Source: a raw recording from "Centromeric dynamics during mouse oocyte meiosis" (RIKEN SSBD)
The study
A collection of raw confocal time-lapses of mouse oocytes in meiosis, covering SUMO, PIAS ligases, Sgo2 and PP2A at centromeres, and centromeric cohesion.

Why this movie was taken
It is one of several recordings of a two-tag kinetochore reporter, made with either a cleavable or a non-cleavable Rec8 fragment. This oocyte expresses mEGFP-Rec8f(nc)-mCherry-CENP-C, by its name the non-cleavable version, presumably the control. If the fragment between the tags were cut, mEGFP could separate from mCherry-CENP-C. Left: fluorescence, green mEGFP and magenta mCherry (overlap looks white), probably both on this fusion; the archive's colour key seems copied from another set. It is a maximum projection of only 5 planes 3.9 µm apart, so spots may be missed or overlap. Right: transmitted light, middle plane only. Field 35 µm, 0.138 µm per pixel; 193 frames about 2 min apart, 0 to 383.1 min. The starting stage is not recorded, and no drug or stimulus is mentioned. Whole-field jumps are probably re-centring; one frame is missing (black). Images are smoothed, with gamma 0.8 and fixed contrast; bleaching is uncorrected.

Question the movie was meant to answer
How do the two tags at kinetochores behave over time in meiosis when the Rec8 fragment joining them is the non-cleavable version?

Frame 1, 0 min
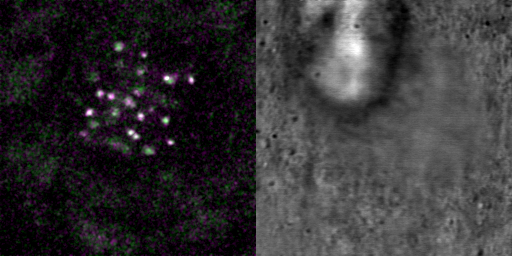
This mouse oocyte is in meiosis, and its chromosomes have not separated. In meiosis I, homologous chromosomes are joined as 20 bivalents by cohesin containing Rec8, and sister kinetochores act together. From other work, separase stays inhibited until the anaphase-promoting complex destroys securin and cyclin B1. It then cuts Rec8 along the arms, while Sgo2–PP2A is thought to keep a small centromeric fraction of Rec8 dephosphorylated and resistant, so sisters stay joined until meiosis II (PMC9656630).

The reporter places a Rec8 fragment between mEGFP and mCherry-CENP-C, which anchors it at kinetochores. Cleavage would free mEGFP and leave mCherry behind; this non-cleavable version should keep both tags together through anaphase, showing what bleaching, movement or CENP-C turnover do on their own.

Now about 27 kinetochore foci occupy a region about 15 µm across, with no plate seen edge-on and no two separated sets. Most carry both tags, as expected for an intact fusion, although their balance varies, perhaps through noise or focal depth. Transmitted light shows no clear nuclear envelope, and smooth, granule-poor cytoplasm lies beside the foci, possibly where a spindle is forming. The bright, rounded shape overlapping part of the cluster also appears over another oocyte recorded that day, so it is probably optical and not part of this cell. Prometaphase I is the likeliest stage, but meiosis II cannot yet be excluded.

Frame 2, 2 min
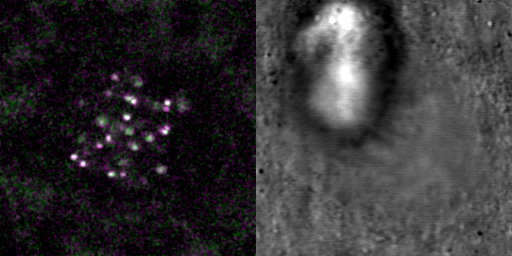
The kinetochores are still moving without having visibly congressed. Most of the displacement is shared: the focus cluster and the neighbouring bright shape moved together by about 4 µm, as expected from re-centring. Once that shift is removed, about half of the foci fall within roughly 0.5 µm of an earlier one, more than chance overlap would give, while the rest of the pattern has changed. In a 2-min interval that fits prometaphase, when kinetochores are pushed and pulled by motors and unstable microtubule attachments, but chromosomes rotating or passing between widely spaced planes would look similar.

The cluster keeps roughly the same extent, with neither an edge-on plate nor two departing sets. Several foci now lie in close pairs about 1–2 µm apart; these could be sister kinetochores, homologous partners or chance neighbours, so they do not settle meiosis I versus II.

Both tags remain on most kinetochores, consistent with intact fusion. Small offsets between the tags at a few foci probably reflect movement between channel exposures or noise, not cleavage.

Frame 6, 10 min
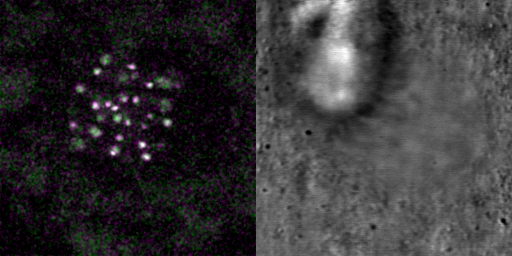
The kinetochores are still in an unaligned, prometaphase-like arrangement, making modest movements without congressing. After another shared shift between 2 and 4 min, several foci can be followed: those at the cluster's edge usually move no more than about 1–1.5 µm per 2 min and stay in roughly the same relative places. The cluster remains about 14–15 µm across. This looks like kinetochores held locally by an immature spindle or by their chromosomes, with no lasting net pull toward an equator, although depth movements are poorly sampled.

One pair at the edge keeps a spacing of roughly 1.5–2 µm from 4 to 10 min, so it is probably physically linked, but whether as homologues or sisters is unclear. About 30 foci are now resolved; meiosis I would supply up to 40 sister-kinetochore pairs, but separately resolved sisters in meiosis II could give the same number.

mEGFP remains at most mCherry-CENP-C foci. Their balance varies without a consistent loss of mEGFP, so there is no sign of cleavage, nor would it be expected before anaphase.

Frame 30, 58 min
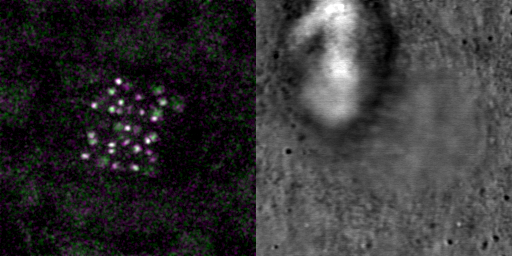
The chromosomes spend these 48 minutes rearranging without visibly aligning or separating. Kinetochores change neighbours, and small groups jut from different edges at 26 and 50 min and are later hard to trace. Yet the cluster stays about 12–15 µm across, slightly more compact at 58 min. Unstable attachments and opposing motor forces probably shuffle chromosomes within a confined spindle region, as in prometaphase I, which from other work lasts hours in mouse oocytes.

A plate seen face-on would also project as a scattered disc, so alignment in depth is not excluded. The smooth cytoplasm, now better outlined and lying partly to one side of the kinetochores, could be spindle excluding organelles, but does not give its axis.

Several foci now form pairs roughly 1 µm apart, still ambiguous between sisters and chance neighbours. mEGFP remains with mCherry-CENP-C at most foci, so the non-cleavable fusion looks intact, though separase has not yet put it to the test.

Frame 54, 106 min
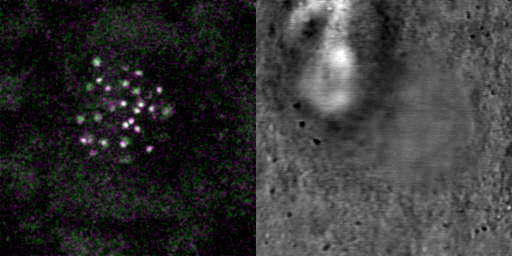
The chromosomes are still held in one group while individual kinetochores partly reshuffle inside it, so this looks like continued attachment-correcting or balanced-force movement with no sign of anaphase. Neighbour relations change within each 8-min step, and a gap that splits the foci into two bands at 66 min has closed by 74 min, too brief to be segregation. The cluster stays about 12–14 µm across. Its persistent confinement suggests that a spindle holds the chromosomes, and the smooth, organelle-poor cytoplasm still overlaps one side of it. Foci pairs about 1 µm apart appear and disappear, and slightly fewer foci are resolved at 106 min, probably through overlap or movement between planes.

A wait of hours would also fit an egg arrested in metaphase II, so duration alone does not give the stage. Other oocytes of this set do favour meiosis I: they carry similarly large, scattered groups that later split with no activation mentioned, and one then extrudes a polar body.

mEGFP remains with mCherry-CENP-C at most foci, and fluctuations in balance show no steady loss. This is a pre-anaphase baseline, not yet a test of resistance to separase.

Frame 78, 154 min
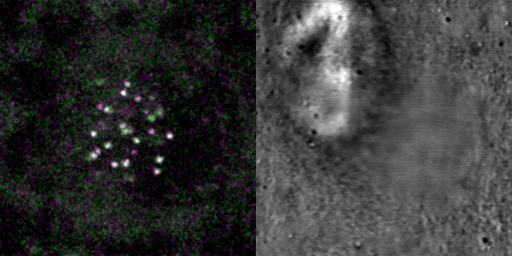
The oocyte still holds its chromosomes as one unsegregated group at 154 min, and its kinetochores keep exchanging neighbours without forming a lasting row or two departing sets. The group stays about 13–15 µm across through 146 min, then measures about 11 by 12.5 µm at 154 min. This could be a start of tightening toward an equator, but it is one frame, and a similar compaction at 58 min did not last; rotation or foci lost between planes could also do it. Unresolved attachments or balanced pulling on a confined spindle remain the likeliest basis for the shuffling. The cluster sits at the edge of the smooth cytoplasm rather than centred in it, so calling that zone the spindle remains a guess.

Most kinetochores keep both mEGFP and mCherry-CENP-C. At 154 min a few favour one tag or the other, in both directions, which fits noise, focal depth or motion between exposures better than cleavage. Without anaphase, the non-cleavable linker is still not tested against active separase.

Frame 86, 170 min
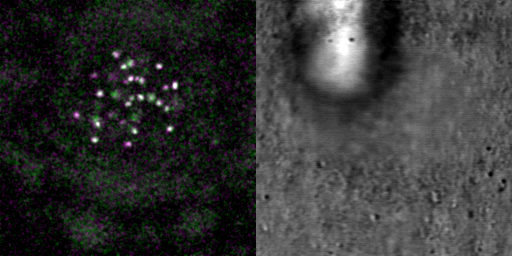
The oocyte still has not aligned or separated its chromosomes, and the tightening I raised at 154 min did not continue: the kinetochore group spreads back to about 12–13 µm by 160–164 min and spans roughly 13.5 by 12.5 µm at 170 min. Those fluctuations look like chromosomes jostling inside a confined region, or the group tilting, rather than steady congression.

Several kinetochores line up loosely across the middle of the group, clearest as a row about 8 µm long at 164 min and as a curved series at 170 min. Some chromosomes might be reaching an equator, but as many kinetochores lie on either side and the row's members cannot be followed, so chance overlap in projection is equally plausible.

About 35 foci are resolved at 164 min and fewer at 170 min; the neighbouring structure sharpens and blurs, so focal drift could explain this. mEGFP stays with mCherry-CENP-C at most kinetochores, extending the pre-anaphase baseline.

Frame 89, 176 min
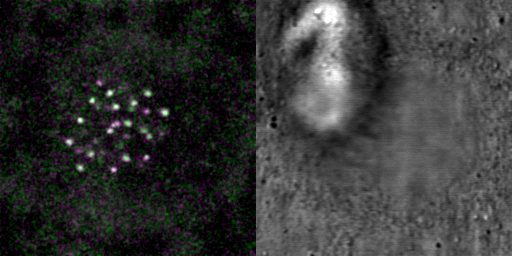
The oocyte still holds its chromosomes in one unsegregated group, about 13 by 12 µm, and over these 6 minutes that group behaves as a connected assembly. After the shared drift is removed, two thirds or more of the foci match from one 2-min frame to the next within about 0.5 µm, and eight or nine outer kinetochores can be followed throughout in nearly the same arrangement. Spindle attachments probably anchor them, although chromosome crowding could also limit their movement. My earlier emphasis on neighbour exchange needs tempering: some of the apparent reshuffling between widely spaced frames may have been slow rotation of the whole group.

The inner kinetochores change more. The curved series at 170 min breaks into shorter clusters, with three foci close together at 174 min, so it has not become a lasting equatorial row.

mEGFP remains with mCherry-CENP-C at most kinetochores. About a third of the foci favour mCherry at 174 min and almost none favour mEGFP, but by 176 min the two are balanced again, a group-wide flicker better explained by imaging than by cleavage.

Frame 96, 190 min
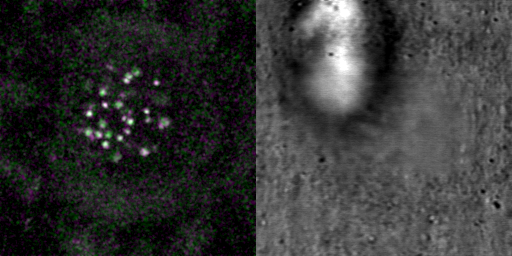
The oocyte still holds its chromosomes as one unsegregated group, and the outer kinetochores continue to behave as a connected assembly. After a shared shift between 176 and 178 min is discounted, foci at several edges can be followed through 188 min in much the same arrangement, while inner foci change more. This supports attachment to a common spindle, though crowding could also restrain them.

The group narrows along one axis, from about 13–14 µm at 180 min to 12 µm at 186–188 min and 11 µm at 190 min, while the other axis stays near 12–13 µm. Chromosomes may be drawing together, or the assembly may be tilting. The last step is least secure, because the neighbouring structure also changes focus at 190 min and some outer foci fade; earlier compactions reversed. No equatorial row has formed.

mEGFP and mCherry-CENP-C remain together at most kinetochores, with only fluctuating balance, so the fusion still looks intact before anaphase.

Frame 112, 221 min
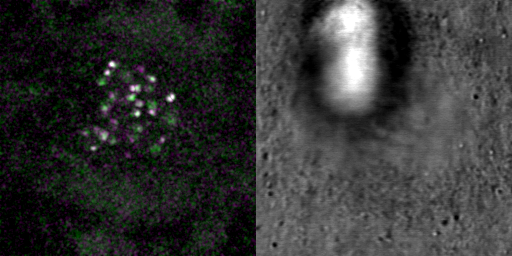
The oocyte still holds its chromosomes as one unsegregated group, and the narrowing at 190 min did not lead to alignment. The kinetochores spread over roughly 11–13 µm in both directions from 196 to 221 min, with no lasting equatorial row and no departing sets.

The outer kinetochores again look like parts of a connected assembly. A close pair at one edge, a small cluster at the opposite corner and a solitary focus nearby recur in similar relative places, although 3–10-min gaps make their identities provisional. The edge pair's spacing varies from about 0.5 to 1.4 µm. Probably linked kinetochores are being pulled and relaxed or are tilting, but this does not distinguish sisters from homologues.

By 221 min the lower foci look fainter while the neighbouring structure changes focus, so this is not evidence of kinetochore loss. mEGFP and mCherry-CENP-C still coincide at most foci, extending the intact-fusion baseline without testing it in anaphase.

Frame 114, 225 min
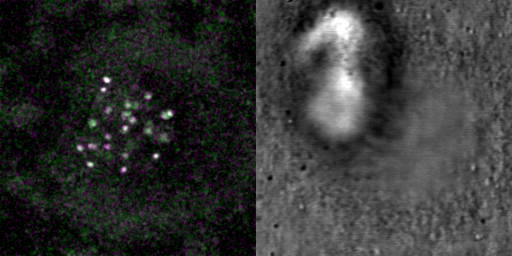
The oocyte still holds its chromosomes as one unsegregated group, and over these 4 minutes the outer kinetochores keep almost the same arrangement. They share a drift of about 2 µm. Once this is removed, six landmarks around the group's edge, including the close pair and the small cluster opposite, match within roughly 0.5 µm. The group remains about 12 by 12 µm, with no equatorial row. This strengthens the case for a connected assembly, probably held by spindle attachments, though crowding could also restrain it.

Inner movement is more local: three foci near one edge form a row about 2 µm long at 223 min and nearly 4 µm at 225 min. One kinetochore may have been pulled inward, but a different focus coming into view could look the same.

The faint lower foci from 221 min are bright again by 225 min, so their dimming was indeed focal rather than loss. mEGFP and mCherry-CENP-C still coincide at most kinetochores, with no sign of linker cleavage before anaphase.

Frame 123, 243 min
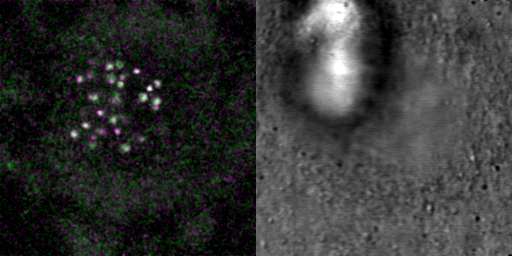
The oocyte still holds its chromosomes as one unsegregated group, with part of that assembly staying nearly fixed while another part rearranges. Foci that look like the same kinetochores at one side and the lower edge keep similar relative places throughout. Along the opposite edge, the close pair followed at 225 min remains recognisable at 231 min but can no longer be identified confidently by 235–237 min. Some chromosomes probably shifted or tilted while others stayed anchored, although a change in focus could swap which kinetochores are seen.

From 237 to 243 min, four or five kinetochores at one side keep much the same mutual arrangement, and by 243 min a gap of about 3 µm sets them off. Against roughly twenty foci elsewhere, this is too uneven to suggest anaphase. The whole group spans about 12 by 12 µm, with no lasting equatorial row.

mEGFP and mCherry-CENP-C stay together at most kinetochores, so the linker still looks intact but untested.

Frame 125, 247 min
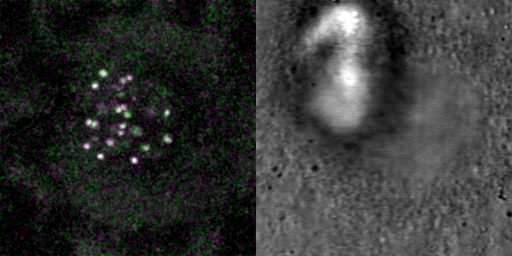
The oocyte still holds its chromosomes as one unsegregated group of about 11 by 12 µm, with no anaphase or equatorial row. Between 243 and 245 min the group shares a drift of about 1.5–2 µm. Once this is removed, the side cluster noted at 243 min keeps roughly its arrangement, so it was not moving off toward a pole. By 247 min only one or two foci are clear there, with a faint haze in place of the others. Those kinetochores probably tilted or moved out of the sampled planes.

From 245 to 247 min about ten kinetochores elsewhere match within roughly 0.5 µm, including a side-by-side pair that stays about 0.7 µm apart. Much of the assembly therefore holds still while one side changes, as expected if spindle attachments anchor most chromosomes, although crowding could do the same. About 30 foci are resolved at 245 min and 20 at 247 min.

The clear foci still carry both mEGFP and mCherry-CENP-C, with no one-sided loss of mEGFP.

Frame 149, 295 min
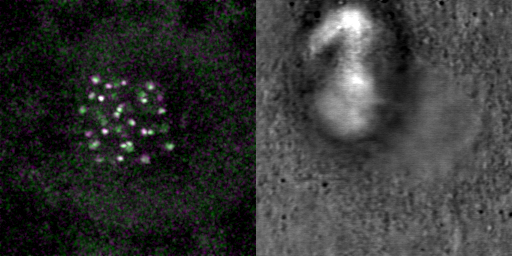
The oocyte still holds its chromosomes in one group while its kinetochores rearrange inside a nearly constant outline. The group spans about 10–12 µm throughout, compared with about 15 µm at the start. The number of foci and their brightness have hardly changed since then, so bleaching of faint outer foci is unlikely to explain this, and the chromosomes have probably drawn slowly together. Two roughly parallel rows at 263 min and a chain along one side at 279 min are not maintained, so neither shows lasting alignment. Balanced spindle forces probably confine the chromosomes.

A plate seen face-on remains possible, but a division hidden in depth does not: in other oocytes of this set, anaphase about halves the number of resolved kinetochores as the two sets move apart and pack together, whereas close to 27 stay resolved here through 295 min. That also argues against widespread kinetochore loss.

mEGFP and mCherry-CENP-C still coincide at most foci. A pair about 1 µm apart at one edge favours mCherry at 263 min, while what may be the same pair favours mEGFP at 271 min. Cleavage would not restore mEGFP, so noise, motion or focus is likelier.

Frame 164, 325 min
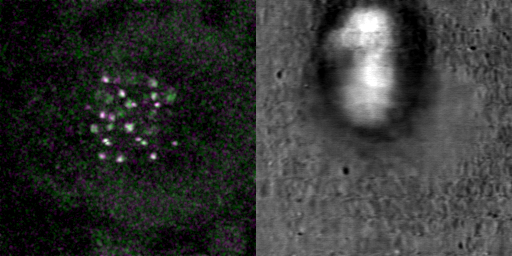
The oocyte still holds its chromosomes in one group, with no visible separation across the image. The group spans roughly 11–13 µm throughout, so the slow tightening I suggested at 295 min has not continued.

Within that limit, kinetochores form temporary alignments. Two roughly parallel rows cross one half of the group at 305 and 311 min but are broken up by 315 min. A longer chain at 319 min is also gone by 325 min. Several chromosomes may briefly reach similar positions along the spindle before unstable attachments or balanced pulling shift them, but tilting of the group could produce the same rows in projection. A focus standing slightly apart at one edge recurs through much of the interval, possibly one anchored kinetochore.

About 30 foci are resolved at 299–305 min and nearer 20–25 from 315 min, as the neighbouring structure changes focus, so kinetochore loss need not be involved. Most clear foci still carry mEGFP and mCherry-CENP-C. At 325 min a diffuse patch favours mEGFP while small foci elsewhere favour mCherry, a mixed pattern that does not suggest cleavage.

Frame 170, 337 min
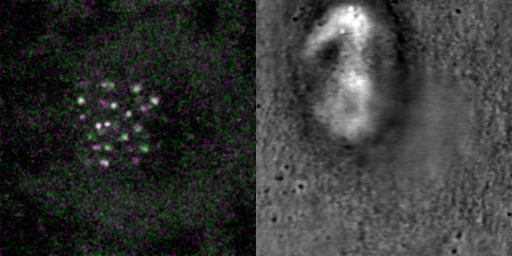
The oocyte still holds its chromosomes in one group, roughly 10–12 by 11 µm, and its kinetochores alternate between two repeating arrangements. The one at 325 min returns at 329 and again at 333 min, while the frames between, at 327 and 331 min, resemble each other instead. The neighbouring bright shape changes brightness in step, so the depth of imaging probably alternates too. My earlier emphasis on rapid reshuffling was therefore too strong: part of it was probably different depths of a fairly stable assembly coming into view. Spindle attachments could provide that stability, though crowding remains possible.

At 335 min kinetochores fall into upper and lower clusters about 1–2 µm apart. By 337 min the gap is less distinct, with several foci keeping their arrangement after a shared drift of about 2 µm, so this was not sustained segregation. Nearly 30 foci at 331 min and about 21 at 337 min again fit focal sampling.

Most clear kinetochores carry both mEGFP and mCherry-CENP-C, so the linker still looks intact but untested by visible anaphase.

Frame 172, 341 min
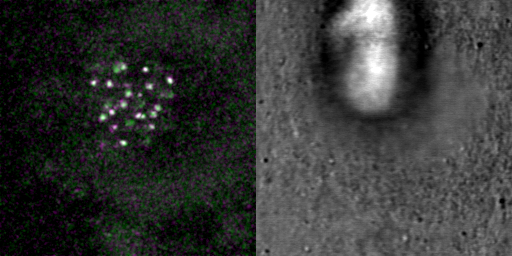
The oocyte still holds its chromosomes as one group, about 10.5 by 11 µm, and its kinetochores seem to keep a stable arrangement. After a shared drift of roughly 3 µm, about a dozen foci at 341 min match 337 min within about 0.5 µm, including outer foci at several edges; about eight would do so by chance, so the likeness is modest. At 339 min the pattern differs more, with nearly 30 foci and a slanting chain at one side that is gone at 341 min. Chromosomes are unlikely to have rearranged and partly returned in 4 min. The imaging planes more probably slid between different depths of the kinetochore assembly.

The transmitted-light blur increases at each step, so my earlier link between focus and pattern was too simple: drift of about one plane spacing could bring the same kinetochores back into view. Spindle attachment, or crowding, could hold this arrangement.

Most clear foci carry both mEGFP and mCherry-CENP-C; the few favouring mEGFP are mostly faint and diffuse. The linker still looks intact, with no visible anaphase to test it.

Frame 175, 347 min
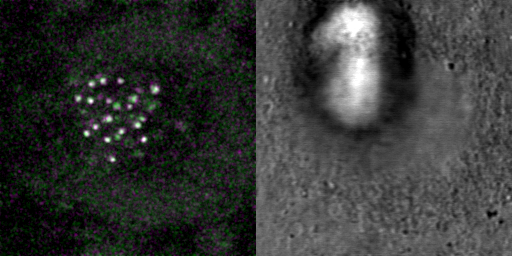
The oocyte still holds its chromosomes in one group, about 10.5 by 11 µm, and its kinetochores again alternate between two arrangements. The pattern at 341 min returns at 345 min, where about 19 of 26 foci match within roughly 0.5 µm, and continues to 347 min with drift and some change. The set seen at 343 min differs from both neighbours but resembles 339 min. This is the clearest A–B–A sequence so far, and it strengthens the idea of kinetochores at different depths sampled alternately by the widely spaced planes.

Each view resolves about 25–29 foci, more than one layer of 20 kinetochores facing a pole would supply, so the views must mix layers. A plate seen nearly end-on, with partner kinetochores facing opposite poles, is still possible but a guess. My prometaphase reading therefore looks less secure: the chromosomes may already be aligned in depth.

One focus about 4 µm outside the group at 345 min is not clear at 347 min, probably a change in depth.

mEGFP and mCherry-CENP-C coincide at most foci, with no visible anaphase to test the linker.

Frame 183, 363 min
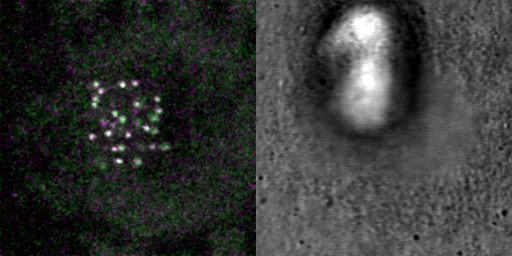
The oocyte still holds its chromosomes in one group of about 11 by 11 µm, and many kinetochores stay put while different ones come into view. At 349 min about ten foci repeat the 347-min arrangement within roughly 0.5 µm. A different set appears at 353 min. A row of four along one edge and three foci opposite then recur at 355 and 357 min, but are only partly recognisable by 363 min. This fits an anchored assembly sampled at varying depths, but the patterns no longer alternate cleanly, so the two-layer, end-on plate remains a guess.

The outlying kinetochore lost after 345 min probably reappears at 353 min, about 3 µm outside the group, and is diffuse at 355 min. A focus at 361–363 min lies nearer the edge; it may be that kinetochore moving inward by about 2 µm, or another one. A single straggler suggests incomplete alignment rather than anaphase.

mEGFP and mCherry-CENP-C remain together at most foci, so the linker still looks intact but untested by visible anaphase.

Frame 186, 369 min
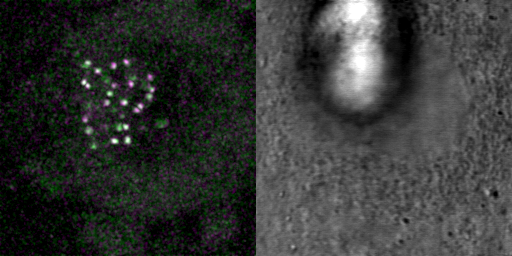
The oocyte still holds its chromosomes in one anchored group, about 9.5 by 11.5 µm without its straggler. After a shared drift of roughly 3 µm, about a dozen kinetochores at 369 min match the 363-min arrangement within about 0.5 µm. Another pattern intervenes at 365 min and is largely repeated at 367 min, with about nine foci in common. Each pattern therefore appears twice, which strengthens the two-layer reading that I had weakened at 363 min. A plate seen nearly end-on could produce these layers, but so could a thick, unaligned group held by spindle attachments or crowding.

A kinetochore persists outside the group, sharp at 367 min and diffuse at 369 min, roughly 4 µm from its clear neighbours. Inward movement suggested at 363 min is thus not supported; that chromosome probably remains imperfectly aligned.

mEGFP and mCherry-CENP-C coincide at most clear foci. Several upper foci favour mCherry at 369 min while the straggler favours mEGFP, a mixed balance that does not indicate cleavage without visible anaphase.

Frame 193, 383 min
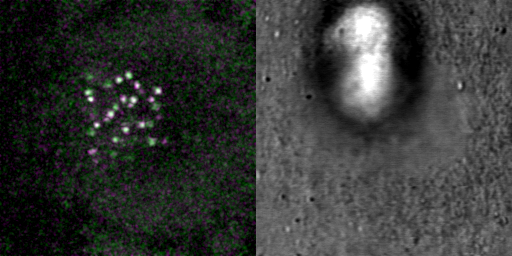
The oocyte reaches the end of the recording with its chromosomes still in one anchored group, about 11 by 11–12 µm, without visible anaphase or a lasting equatorial row. Once drift is removed, many lower kinetochores keep one arrangement at 369, 373, 375 and 379 min. Another appears at 371 min and partly recurs at 381–383 min, where at least seven foci match within about 0.7 µm. This again favours a stable assembly sampled at different depths, without proving an end-on plate.

The straggler persists to 379 min, shifting only about 1 µm back and forth. At 383 min a faint focus lies just outside the group, so the chromosome probably left the sampled planes rather than congressing.

mEGFP and mCherry-CENP-C coincide at most kinetochores to the end, so the non-cleavable fusion appears stable over 6.4 h before anaphase. Whether it resists active separase is unanswered here. The recording probably stopped before a delayed anaphase I: other oocytes of this set, starting with similar groups, divide at anything from the first minutes to about 7 h, and one has not divided by 9 h. Metaphase II arrest is less likely but not excluded.

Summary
In mouse oocytes, cohesin containing Rec8 holds chromosomes together until separase cuts it at anaphase. This reporter places a non-cleavable Rec8 fragment between mEGFP and mCherry-CENP-C, anchored at kinetochores. From 0 to 383 min the oocyte kept its chromosomes in one group, with no anaphase. The group narrowed from about 15 µm at 0 min to roughly 12 µm by 225 min and 10–12 µm from 295 min, apart from a straggler. Close to 27 foci stayed resolved at steady brightness, so this is probably real tightening and not loss of dim foci. Temporary rows, as at 164, 263 and 305–311 min, never became a lasting plate. About half or more of the foci keep their arrangement from one 2-min frame to the next, throughout the movie, and most of that likeness fades over 20–40 min. Arrangements also alternate and recur, clearest at 325–333, 339–345 and 363–369 min, which suggests an anchored, slowly changing assembly sampled at different depths, probably held by a spindle. A metaphase plate seen nearly end-on is possible. Prometaphase or metaphase I is likeliest, because other oocytes of this set start with similar groups and divide with no activation mentioned, one then extruding a polar body; metaphase II is not excluded.

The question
The movie answers this partly. Before anaphase the two tags stay together: both are present at about 98% of resolved kinetochores on average, and their ratio stays flat for 383 min, with mEGFP not falling relative to mCherry. Individual foci favour one tag or the other about equally often, which fits noise, focus or movement between exposures better than cleavage. This oocyte does not test the linker against active separase, because it never divides: separation hidden in depth is unlikely, since the number of foci never falls as it does at anaphase in other oocytes. Those oocytes supply the missing test. The cleavable version also looks intact before anaphase, but as one such oocyte separates its chromosomes its mEGFP-to-mCherry ratio falls to about 0.4 within some 15 min, while in two non-cleavable oocytes it stays near 1 through separation. Similar separase sensors in other work also lose their distal tag at anaphase I (PMC12017502, PMC12436617).

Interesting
1. Kinetochore arrangements alternate, as at 325–333 and 339–345 min, with different patterns between. They could be kinetochores facing opposite poles of an end-on spindle, but each view holds 20–30 foci, so the planes mix layers. I have moderate confidence in sampling of a stable assembly at different depths, but low confidence in a plate. Finer z-sampling with tubulin and DNA labels would test this.

2. One kinetochore apparently stays about 3–4 µm outside the group from 345 to 379 min, with gaps. It could belong to a chromosome that is misaligned or detached from its partner. I am moderately sure it persists, but not of its cause. Three-dimensional tracking with DNA label, Mad2 and cold-stable microtubules would help.

3. A smooth zone of cytoplasm, poor in granules and in background mEGFP, stays beside the chromosomes, which lie toward one side of it. It is probably the spindle region, with moderate to low confidence; tubulin labelling would settle it. The bright, rounded shape over the chromosomes is not a polar body: the same shape lies over another oocyte recorded that day, so it most likely belongs to the optics and gives no clue to the stage.

